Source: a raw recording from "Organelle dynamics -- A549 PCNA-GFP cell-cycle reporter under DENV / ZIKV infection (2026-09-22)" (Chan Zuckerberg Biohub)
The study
Live human lung adenocarcinoma cells (A549), with PCNA endogenously tagged with GFP, were left uninfected or infected with dengue or Zika virus at MOI 5 and imaged on a combined label-free and light-sheet microscope. Each condition has one well and 28 fields; fields of one well can overlap.

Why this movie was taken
It is one field of a systematic collection made to follow organelle and cell-cycle markers during infection; it was not chosen for what it shows and may be uneventful. This well received dengue virus. Left: PCNA fluorescence (white), a reporter of DNA replication foci in S phase. Right: label-free phase of the same field, one plane. No channel reports which cells are infected. 91 frames, 30 min apart, from 3 to 48 h after infection, so virus was added before filming; 0.227 µm per pixel, each panel about 135 by 189 µm. The fluorescence projection may not span the cells' whole depth; it is shown at fixed contrast with gamma 0.55, and the brightest parts can saturate. Bleaching, drift and focus are uncorrected. The uninfected control is another well.

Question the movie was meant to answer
Do PCNA signal, cell-cycle behaviour and cell appearance change over 3 to 48 h after exposure to dengue virus, and if so how and when?

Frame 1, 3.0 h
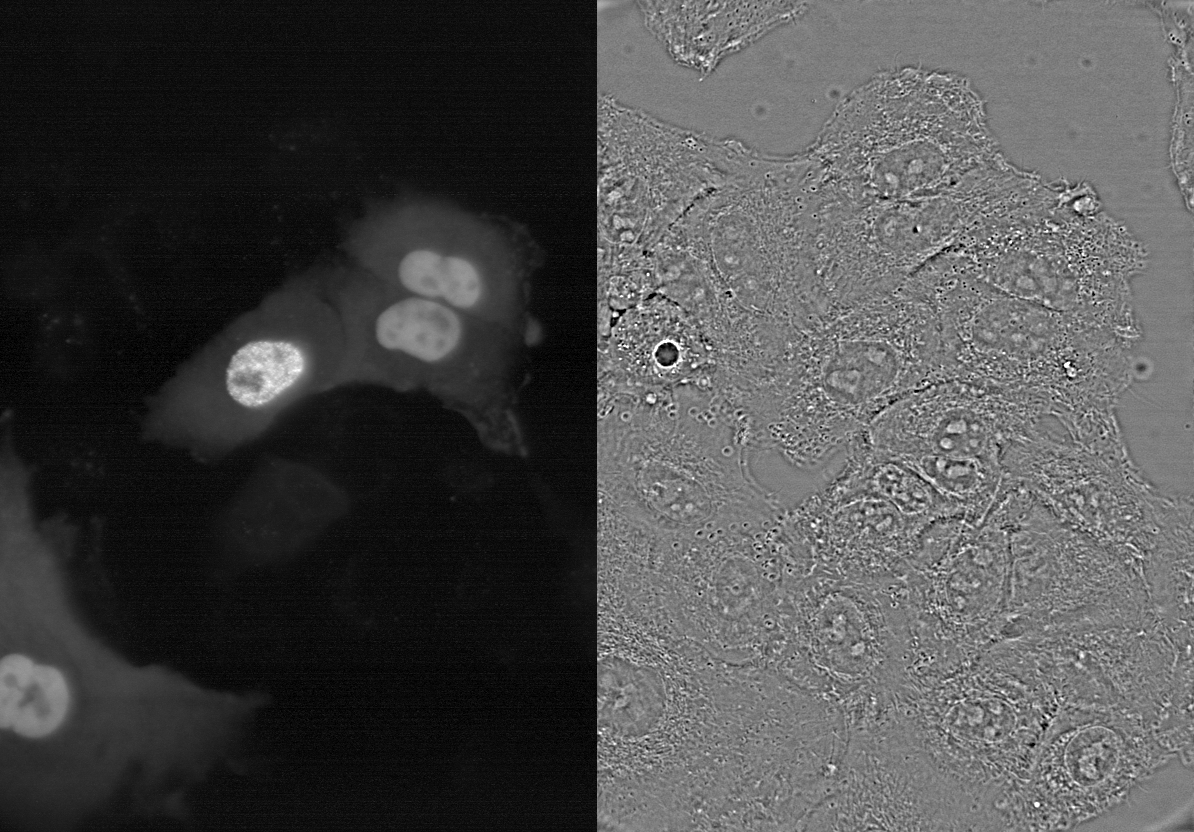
These A549 cells form a spread epithelial sheet with a free edge, and three of the four clearly PCNA-GFP-positive cells are outside visible S phase. PCNA is the sliding clamp that holds polymerases on DNA. It is diffuse in the nucleoplasm in G1 and G2, and gathers into foci where forks are active in S phase. One nucleus is bright and packed with fine foci, so that cell is copying its DNA, probably in early to mid S. The other three hold PCNA smoothly, with dark nucleoli, which fits G1 or G2; one of them is deeply lobed, or is two overlapping nuclei.

Phase shows many more nuclei than PCNA-GFP does, so most cells here carry little or no detectable tag, and cell-cycle readings will rest on very few cells.

Dengue enters by endocytosis and copies its RNA on remodelled ER membranes in the cytoplasm. In other work, new virions generally appear only after about half a day or later, so 3 h should precede most damage. The cells accordingly look flat and attached, with distinct nucleoli and granular cytoplasm, apart from one holding a large, round, refractile body of unknown origin. Nothing here shows which cells are infected. The test is whether tagged cells keep cycling and the sheet stays intact.

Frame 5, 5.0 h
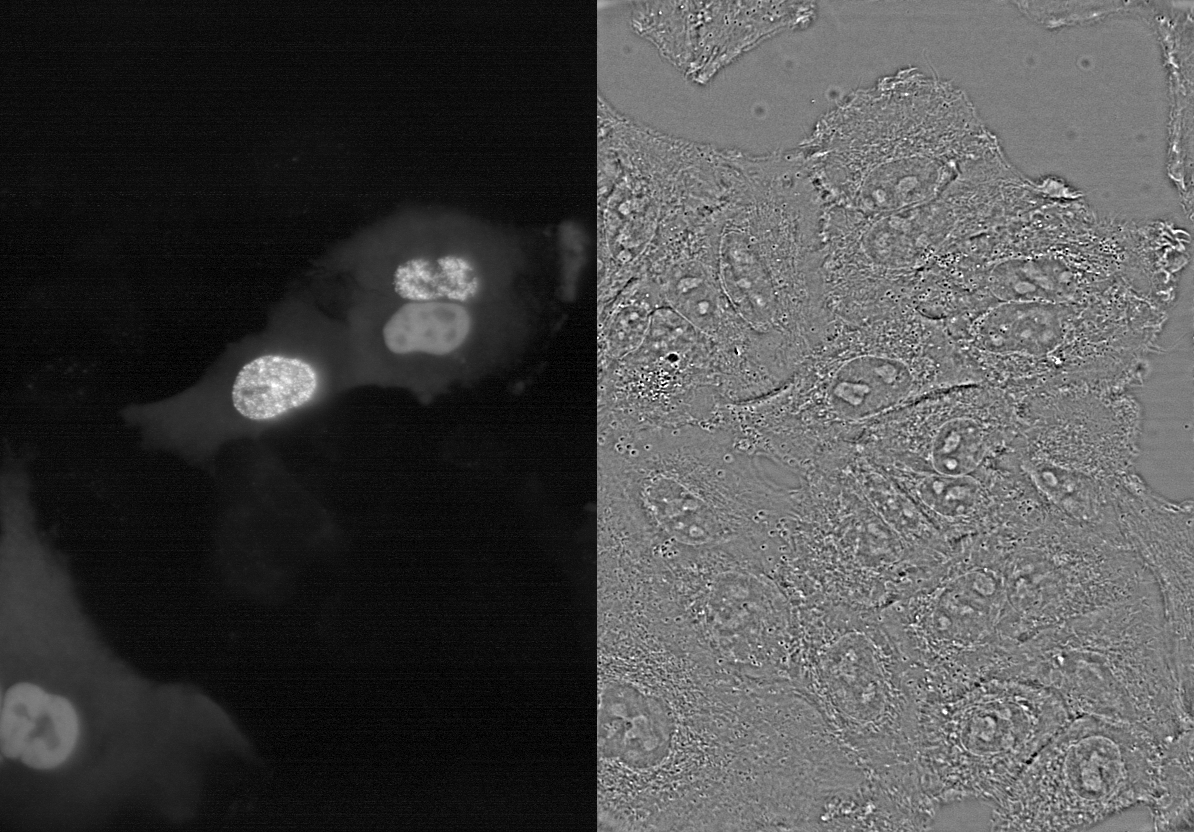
The lobed PCNA-GFP nucleus starts replicating its DNA. Its PCNA is smooth through 3.5 h and gathered into many foci by 4.0 h, so the cell was in G1 and crossed into S phase within about half an hour. The clamp is loaded onto DNA at newly firing origins, which drains the free pool: the nucleoplasm between foci darkens as they brighten. Both lobes switch together, as expected of one lobed nucleus or two nuclei sharing a cytoplasm.

The neighbouring nucleus stays diffuse, so the switch is particular to that cell rather than a field-wide response. The cell already in S keeps its fine, dispersed foci, so it is still replicating. Dengue exposure has therefore not blocked S-phase entry here by 4 h, though this cell may be uninfected.

The sheet remains attached and motile. Edge cells extend and fold back ruffles, and a small gap between cells narrows. The refractile body shrinks steadily, which could be loss of its contents or movement out of the imaged plane.

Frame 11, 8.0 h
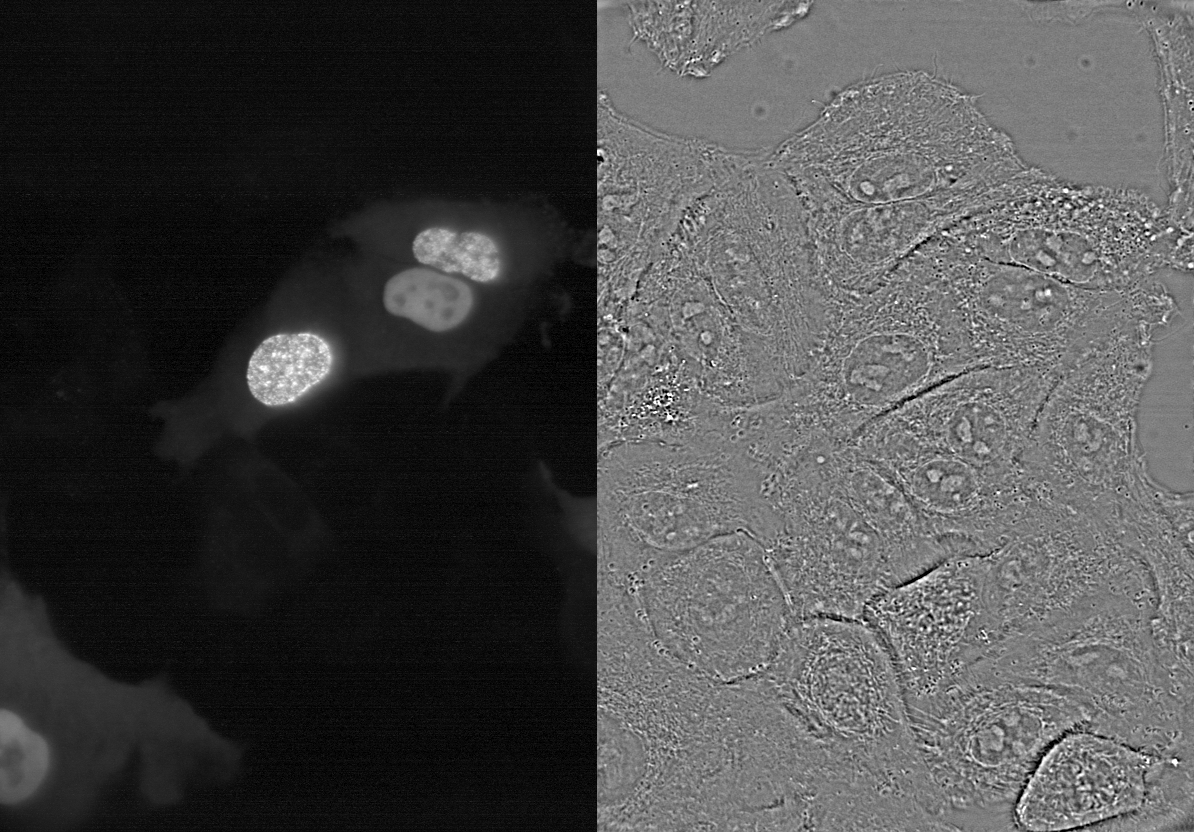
The two PCNA-positive S-phase cells keep replicating their DNA, while three untagged cells lower in the sheet probably enter mitosis almost together. In the brighter nucleus the fine foci become more distinct, with more of them along the nuclear rim. That probably marks progress toward mid S, when forks reach heterochromatin at the periphery. The lobed nucleus keeps its foci for the four hours since S-phase entry, so its forks have not stopped en masse. Its neighbour stays diffuse, still in G1 or G2.

Between 7.5 and 8.0 h, the three cells thicken, draw in steep borders and lose their visible nucleoli and nuclear outlines, while cells lying between them keep both. Losing nucleoli while actomyosin pulls the cell up fits nuclear-envelope breakdown and mitotic rounding, and a focus shift would not spare the cells in between. Shared ancestry or chance could explain the close timing. Viral damage is a weaker reading: it would not obviously remove nucleoli, and dengue progeny are described as leaving cells only from about 12 h [PMC7354628].

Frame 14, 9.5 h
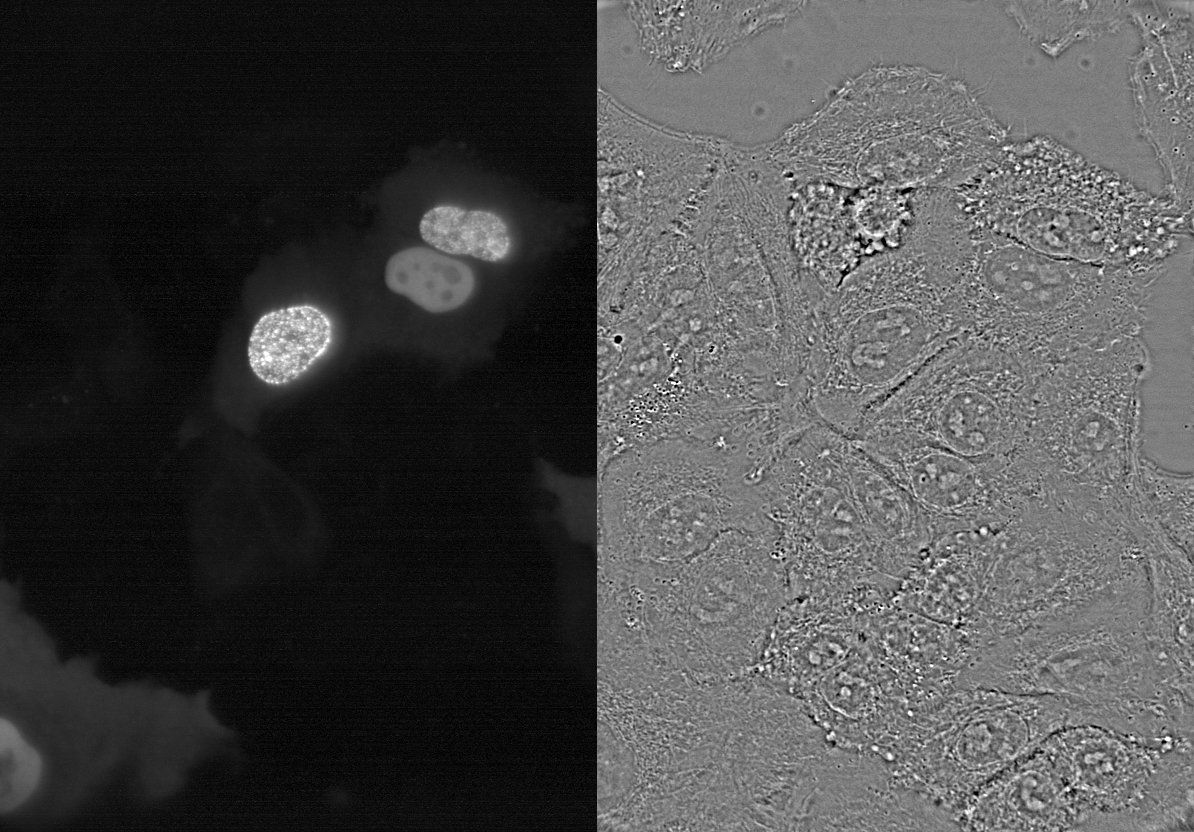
The three compacted lower cells are dividing: by 8.5 h two are blebbing pairs in cytokinesis, and by 9.5 h their daughters are respreading, with nuclei and nucleoli visible again. The third is a single blebbing oval at 8.5 h and apparently two respreading cells by 9.0 to 9.5 h, so it very probably divided too. An untagged cell beside the tagged group follows, rounding by 9.0 h and blebbing by 9.5 h, probably in late division. Blebs at this stage fit cortical actomyosin contracting as the furrow closes. Dengue exposure has not stopped division here, though none of these cells is known to be infected.

The brighter PCNA nucleus has sharper foci and a stronger rim, fitting mid S. The lobed nucleus still replicates, while its cytoplasm becomes coarser and more knobbly at the edge, from blebbing, vesicles or retraction. Infection is only one possible cause. The diffuse neighbour is unchanged.

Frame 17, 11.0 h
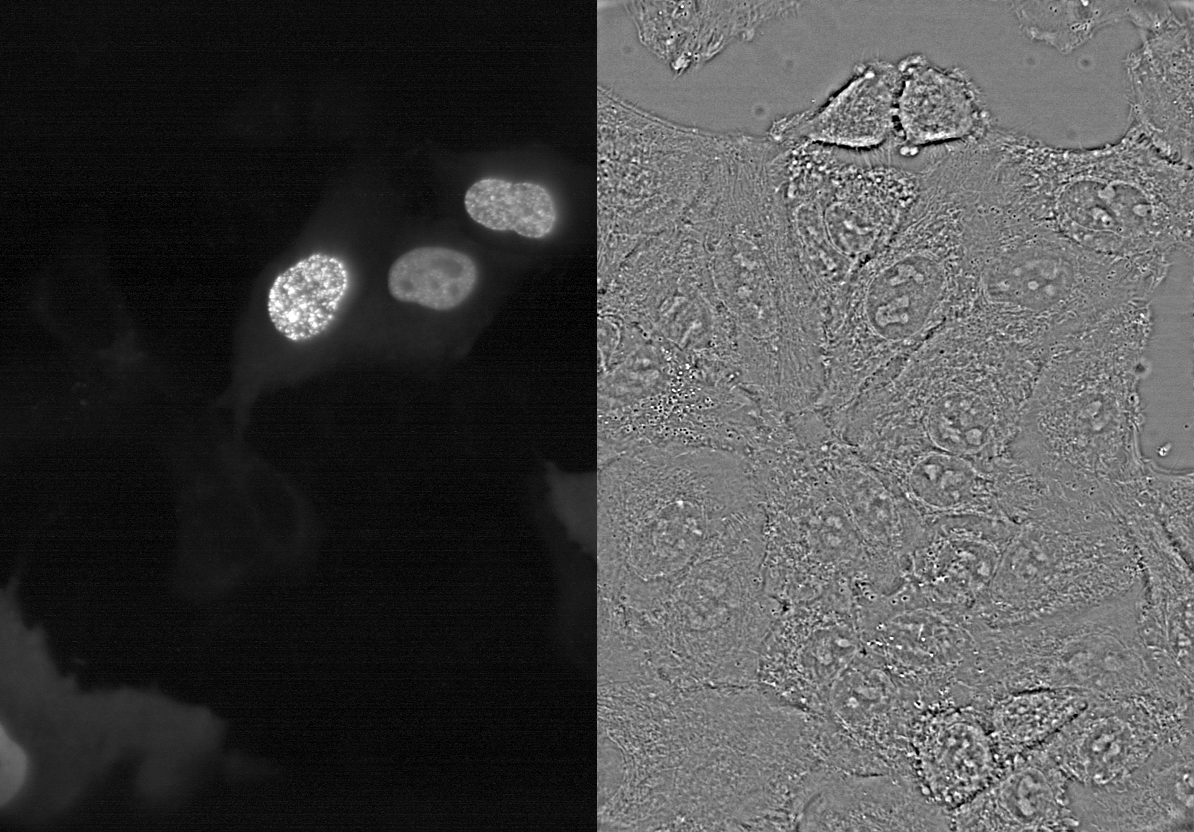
The previously diffuse tagged nucleus now begins replicating its DNA. Its PCNA is smooth through 10.5 h but finely speckled at 11.0 h, as clamps load at early-firing origins. It was therefore in G1, and all three central tagged cells are now in S phase. The brightest nucleus gathers its PCNA into coarser, more separate foci, probably as replication shifts toward clustered, later-replicating heterochromatin. The lobed nucleus keeps fine foci seven hours after S entry. Its knobbly cytoplasm has smoothed and respread, so that change was reversible and was not progressive viral damage.

Untagged cells also keep dividing. A lower cell thickens by 10.0 h and is a blebbing pair by 10.5 h. A spread cell at the free edge rounds by 10.5 h, still anchored by retraction fibres, and is two daughters by 11.0 h. The earlier blebbing cell beside the tagged group is respreading. Dengue exposure has blocked neither S entry nor cytokinesis in these cells by 11 h, though their infection status is unknown.

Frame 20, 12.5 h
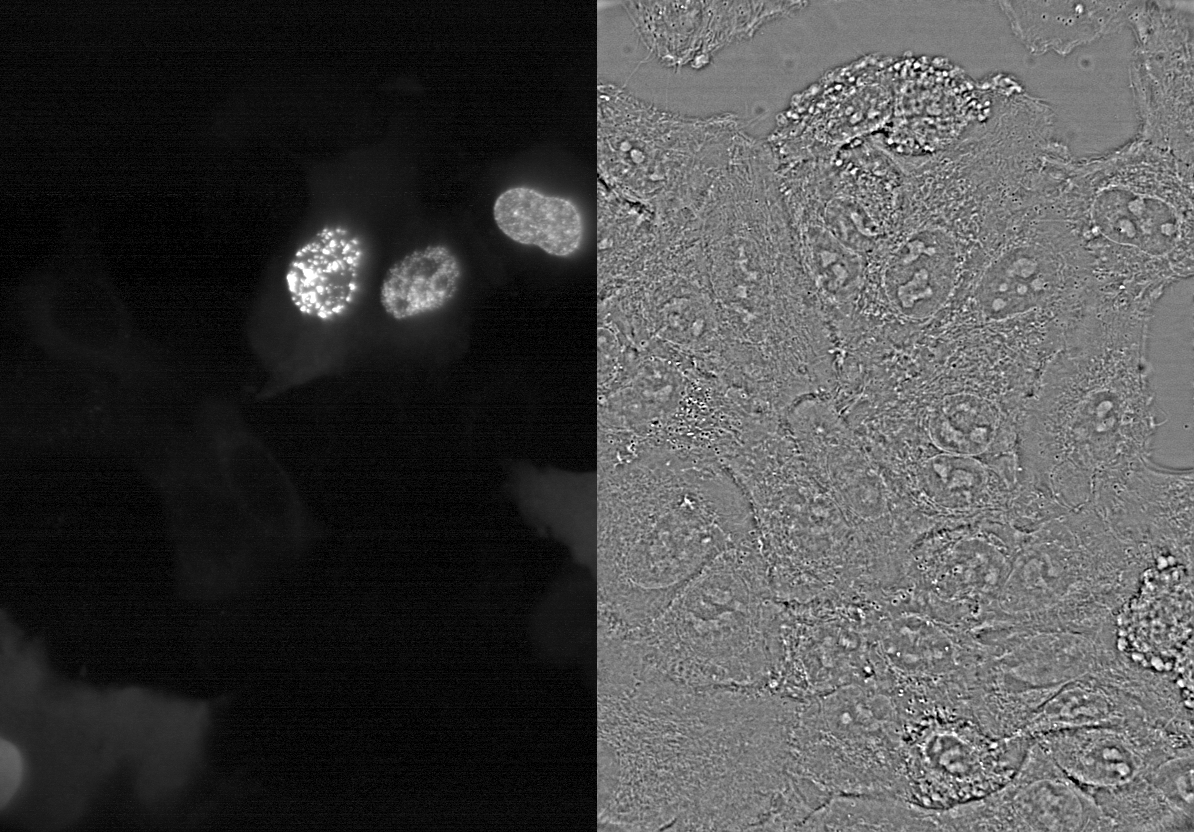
The three tagged cells now sit at visibly different stages of S phase, so replication is advancing in each on its own schedule. The newest entrant confirms its G1-to-S transition: its faint speckle at 11.0 h becomes distinct foci by 11.5 h, with darker nucleoplasm between them, and these persist as more origins load clamps. The brightest nucleus merges its PCNA into fewer, larger, widely separated clusters, fitting late S, when the remaining forks work in clustered heterochromatin. The lobed nucleus shows weaker interior foci and a clearer rim, probably nearing mid S, though slowing replication or a focus change could also soften its foci.

Untagged cells keep dividing. One at the sheet's right side rounds by 11.5 h, is two cells by 12.0 h and blebs by 12.5 h. Another, upper left, is round with a probable metaphase plate at 11.5 h and has flattened by 12.0 h. The free-edge daughters bleb and begin respreading, while one lower daughter stays granular. No sustained cytopathic change is evident by 12.5 h.

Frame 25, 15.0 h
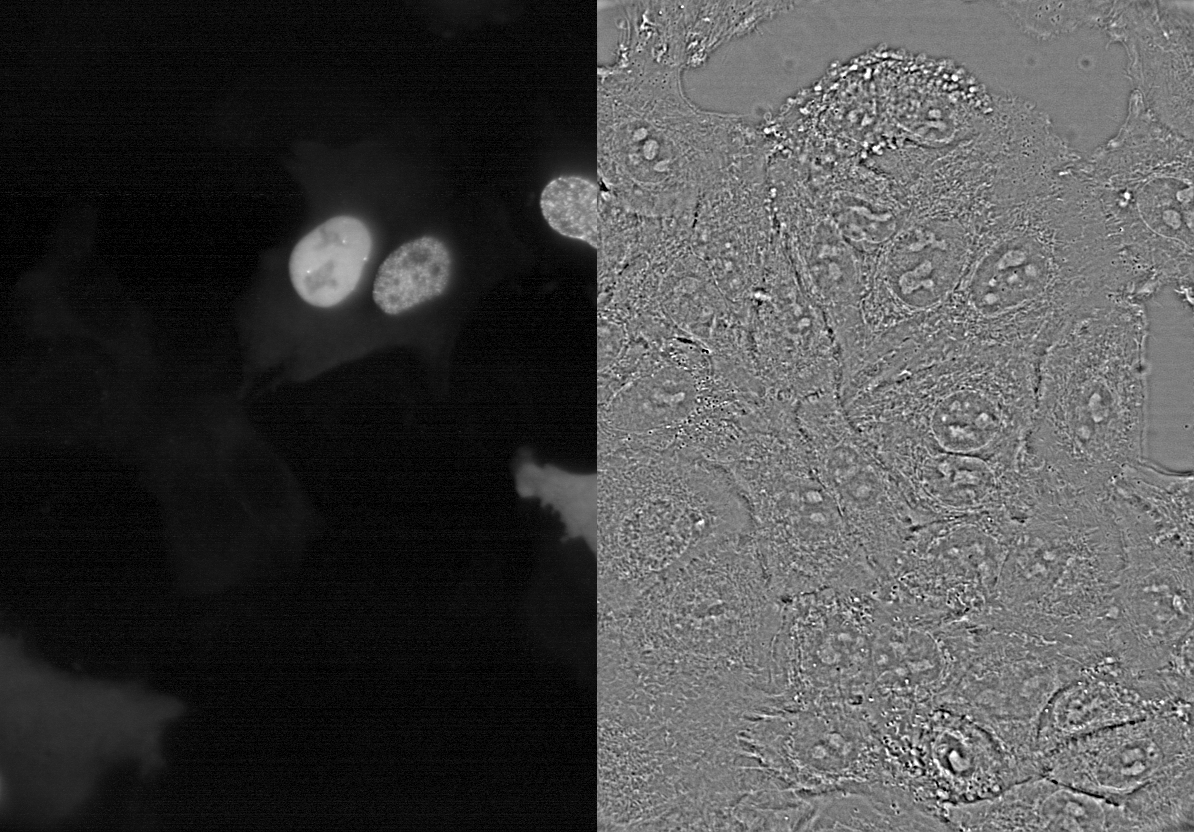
The brightest tagged cell finishes replicating its DNA and enters G2. Its large late-S clusters thin out from 13.0 h, persist at 14.0 h, then mostly vanish by 14.5 h, leaving smooth nucleoplasm, dark nucleoli and a few tiny foci. As the last heterochromatic forks finish, clamps are unloaded (by ATAD5-containing complexes in other human cells), and PCNA returns to the soluble pool. Fork collapse is less likely after this ordered progression. Already in S at 3 h, this cell replicated for at least about 11 h.

Its neighbour keeps dense foci. The lobed nucleus, now partly out of view, keeps a bright rim and discrete foci, so it is still in S about 11 h after entry.

An untagged cell beside the tagged group rounds by 13.5 h on retraction fibres, with a probable metaphase plate, then elongates, blebs and respreads by 14.5 h. The right-side daughters flatten too. The free-edge pair and one lower cell stay granular hours after division; slow respreading or early injury could explain this.

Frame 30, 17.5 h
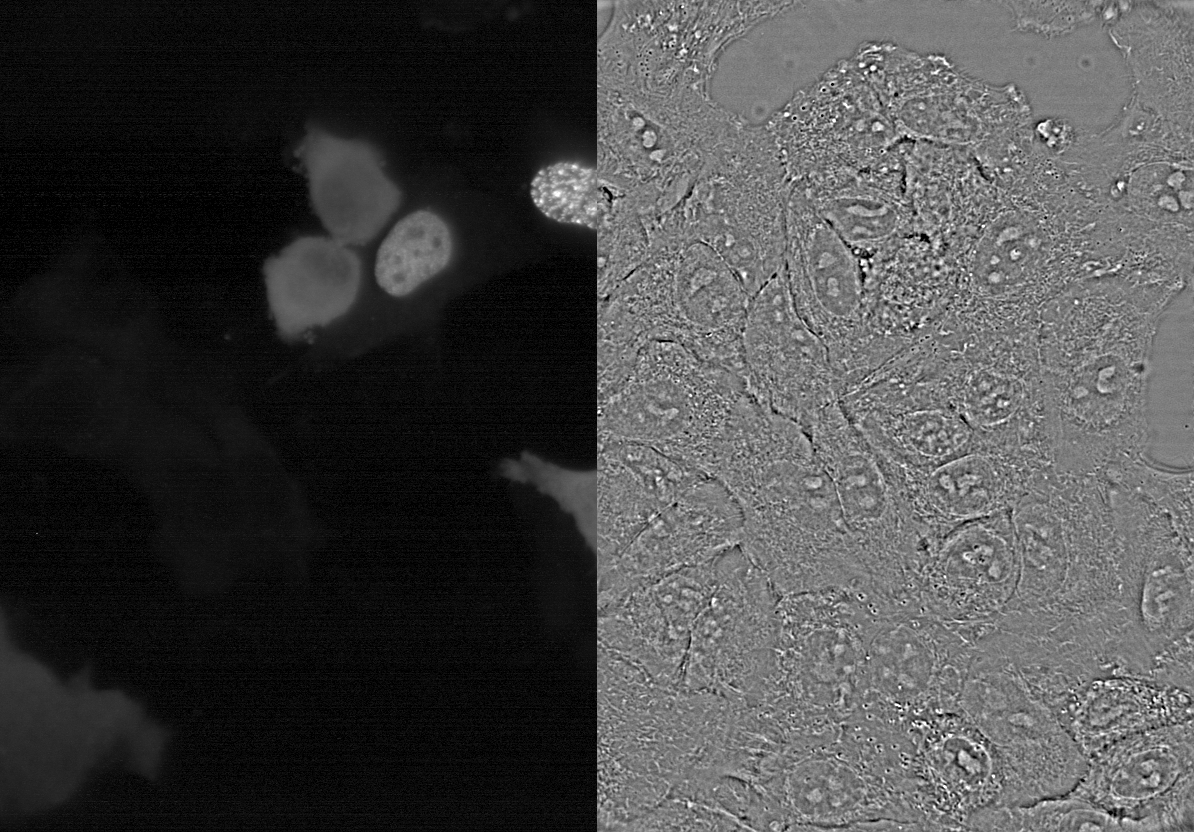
The cell that finished S phase by 14.5 h now completes its cycle. Its PCNA stays smooth and nuclear through 16.0 h, giving a visible G2 of about 1.5 to 2 h. By 16.5 h the nuclear envelope has broken down: PCNA fills the rounded cell except for a dark bar, the metaphase plate, because the clamp is excluded from condensed chromosomes. Two blebbing daughters follow by 17.0 h. At 17.5 h they are respreading with PCNA still mostly cytoplasmic, so nuclear import is not yet restored.

The lobed nucleus gathers coarser, brighter foci, fitting late S some 13 h after entry, so its forks are slow but progressing. Its neighbour's foci lose contrast, through a stage change or focus.

At least two untagged cells round and divide, and a third probably does. The free-edge pair loses its refractile granules and flattens, favouring slow respreading over early injury; the lower cell stays granular. Division therefore continues to 17 h, infection status unknown.

